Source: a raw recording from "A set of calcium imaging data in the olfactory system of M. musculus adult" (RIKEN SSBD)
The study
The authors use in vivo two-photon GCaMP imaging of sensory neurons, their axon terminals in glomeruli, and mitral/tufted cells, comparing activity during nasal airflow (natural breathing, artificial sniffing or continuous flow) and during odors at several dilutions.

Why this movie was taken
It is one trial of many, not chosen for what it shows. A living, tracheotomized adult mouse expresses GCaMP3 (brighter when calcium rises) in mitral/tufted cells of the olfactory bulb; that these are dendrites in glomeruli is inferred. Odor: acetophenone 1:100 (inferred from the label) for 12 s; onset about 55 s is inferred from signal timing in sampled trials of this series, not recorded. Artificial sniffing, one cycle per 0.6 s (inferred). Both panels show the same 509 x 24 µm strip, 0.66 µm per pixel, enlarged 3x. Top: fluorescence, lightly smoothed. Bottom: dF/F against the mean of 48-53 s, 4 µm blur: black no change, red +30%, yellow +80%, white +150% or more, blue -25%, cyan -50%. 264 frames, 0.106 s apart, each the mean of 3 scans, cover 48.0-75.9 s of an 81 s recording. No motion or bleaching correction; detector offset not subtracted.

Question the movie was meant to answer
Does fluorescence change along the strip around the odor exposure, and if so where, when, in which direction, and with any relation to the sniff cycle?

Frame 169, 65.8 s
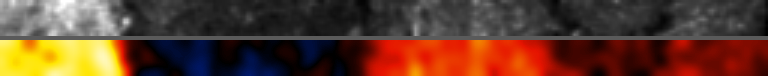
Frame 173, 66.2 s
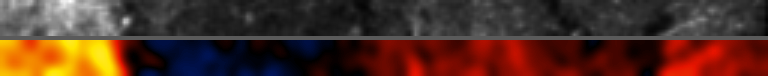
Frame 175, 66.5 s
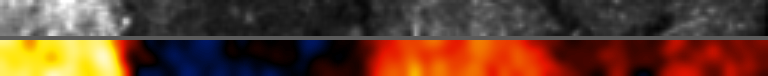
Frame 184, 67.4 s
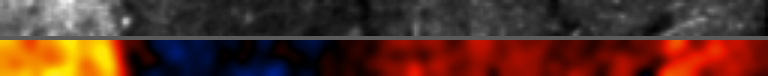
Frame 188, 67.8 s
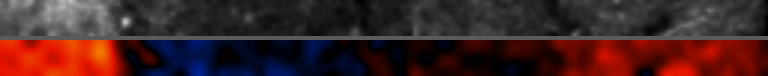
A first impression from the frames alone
A gap of about one sniff before the bright-end tufts resume strong bursts. Seen: after the 67.1 s peak, bright-end tufts give only a remnant at 67.5-67.6 s, sink to about 20% by 68.0 s, then jump to about 65% at 68.4 s and later reach about 80%. The next strong burst falls about two cycles after the last full one, so pacing seems kept while one burst is nearly lost. Inference: simple washout should decline monotonically, so this dip and rebound needs something more: a valve-switch flow transient, brief offset inhibition, or transient receptor desensitization with recovery. Against a complete loss of drive, tufts past the dimmer-end gap and the dim end stay raised at 67.8 s, though slow calcium could do that.

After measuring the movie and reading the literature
One sniff nearly lost when an odor ends
In four of four repeats in one mouse's olfactory bulb strip, the strongest-responding patch nearly skipped exactly one sniff response when a 12-second odor ended and then resumed, but since neither odor nor airflow was recorded, a single sniff of clean air could be the whole cause.

The cause of this event is untested: no valve, flow or odor trace exists. What is seen is firm but narrow: one domain, one strip, one odor dilution, 4 of 4 trials.

A glomerulus-like domain at the bright end of the strip follows every artificial sniff during acetophenone. When the odor ends it nearly misses one sniff, then resumes. In the main movie the last full burst peaks at 67.1 s, fluorescence sinks to +34% at 68.06 s, and bursts return at 68.4, 68.9 and 69.5 s. Rises in the gap cycle are 8-16 points in the four trials against 35-57 during odor, and 47 of 49 later cycles rise by more than 25. The sniff pace is kept. The interval from response onset to last burst is 11.6-11.7 s each time, even when the whole response is a second late, so the gap belongs to odor offset. Motion, repeated frames and saturation do not explain it, and averaging three scans could not erase a 0.6 s burst.

The first reader rightly said that simple washout gives no dip and rebound. Two causes remain. A sniff of clean air or low flow at valve switching, followed by residual odor, is my choice at 65%. The gap response is close to what pre-odor clean-air sniffs give; a second domain, D, fails on the same sniff; and the resumed bursts come 56-67 ms later than odor bursts, between odor and clean-air timing, as weaker odor should. Against it, the residual drive is high, 0.63-0.88 of the odor level on the first sniff back, and an odd order of clean air then residual odor must be assumed.

The rival at 25% is a one-sniff suppression after the concentration drop. In two of four trials drive is still rising on the second sniff back, as recovery would look; in the others it is flat or falling. I had thought that D's small remnant in the gap sniff favoured suppression. Checked against D's own pre-odor cycles, it is within noise, so that argument is withdrawn. The dim-end domains are too noisy to show whether flow continued.

The likely source paper (Iwata et al. 2017, inferred) could not be read. The nearest paper opened, PMC6397952, shows mitral/tufted cells sensitive to concentration steps between sniffs, but I found no skipped burst with recovery. Flow and odor traces, or sensory terminals imaged at several dilutions, would decide.

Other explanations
1) Decrement suppression (about 25%): receptor adaptation or bulb inhibition makes this domain unresponsive for one sniff to residual odor. For: offset-locked in 4 of 4; first post-gap drive below the second in main and other3 (0.70 to 0.94; 0.63 to 0.87), about equal in other2, reversed in other4. Against: most drive returns within one cycle; D fails on the same sniff. My earlier main support, that D responds in the gap sniff but not later, fails its control: D gap rises 9.9, 11.3, 3.2, 4.9 lie within its pre-odor range (means 6-10, maxima 12-14), and the sign of its mean gap drive depends on the assumed decay. 2) Offset rebound or network afterimage (about 5%): bursts keep the imposed period and domain. 3) Clean-air airflow response alone as the source of resumed bursts (about 4%): real but small before odor (2.2-3.1% at 1.67 Hz against 20-23% after). 4) Motion, saturation, splicing, display scaling, random failure (about 1%): a check and 4 of 4 repeats.

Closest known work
Nearest opened: PMC6397952 (passages read): some mouse mitral/tufted cells signal sniff-to-sniff concentration increments or decrements. Same: history-dependent response to a step within one sniff. Differs: spikes and controlled steps, no skipped burst with recovery. Left as new, if not delivery: the one-sniff gap followed by resumed bursts in one domain. PMC13066794 (passages read): OFF activity anticorrelated with ON in glomerular mitral/tufted calcium; here the same domain resumes. PMC3578271 (passages read): OFF and inhibited juxtaglomerular responses. PMC4672005 (passages read): adaptation resembles a 3-10-fold concentration drop. PMC7198493 (passages read): receptor neuron silencing, mainly without OMP. PMC3761593: tried, not in the open collection.

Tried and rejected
D remnant as evidence for suppression: rejected on re-check, because it does not exceed D's pre-odor cycle-to-cycle range, although an exponential extrapolation gave a 7-12 point excess in all four trials. Bright-domain shoulder: excess 7-12 in three trials, about 4 in the fourth, not clearly above clean-air sniff responses. E/F as internal flow record: too noisy. Motion, repeats, saturation and edge effect rejected. Could processing have made it? Each frame averages 3 scans over 0.106 s, which blurs and cannot remove a 0.6 s burst; dF/F uses one fixed baseline; light smoothing is spatial; the excerpt covers the whole event. The unsubtracted detector offset changes percentages, not the gap. Slow GCaMP3 decay makes the post-gap peaks climb. Absolute drive values depend on the assumed decay.

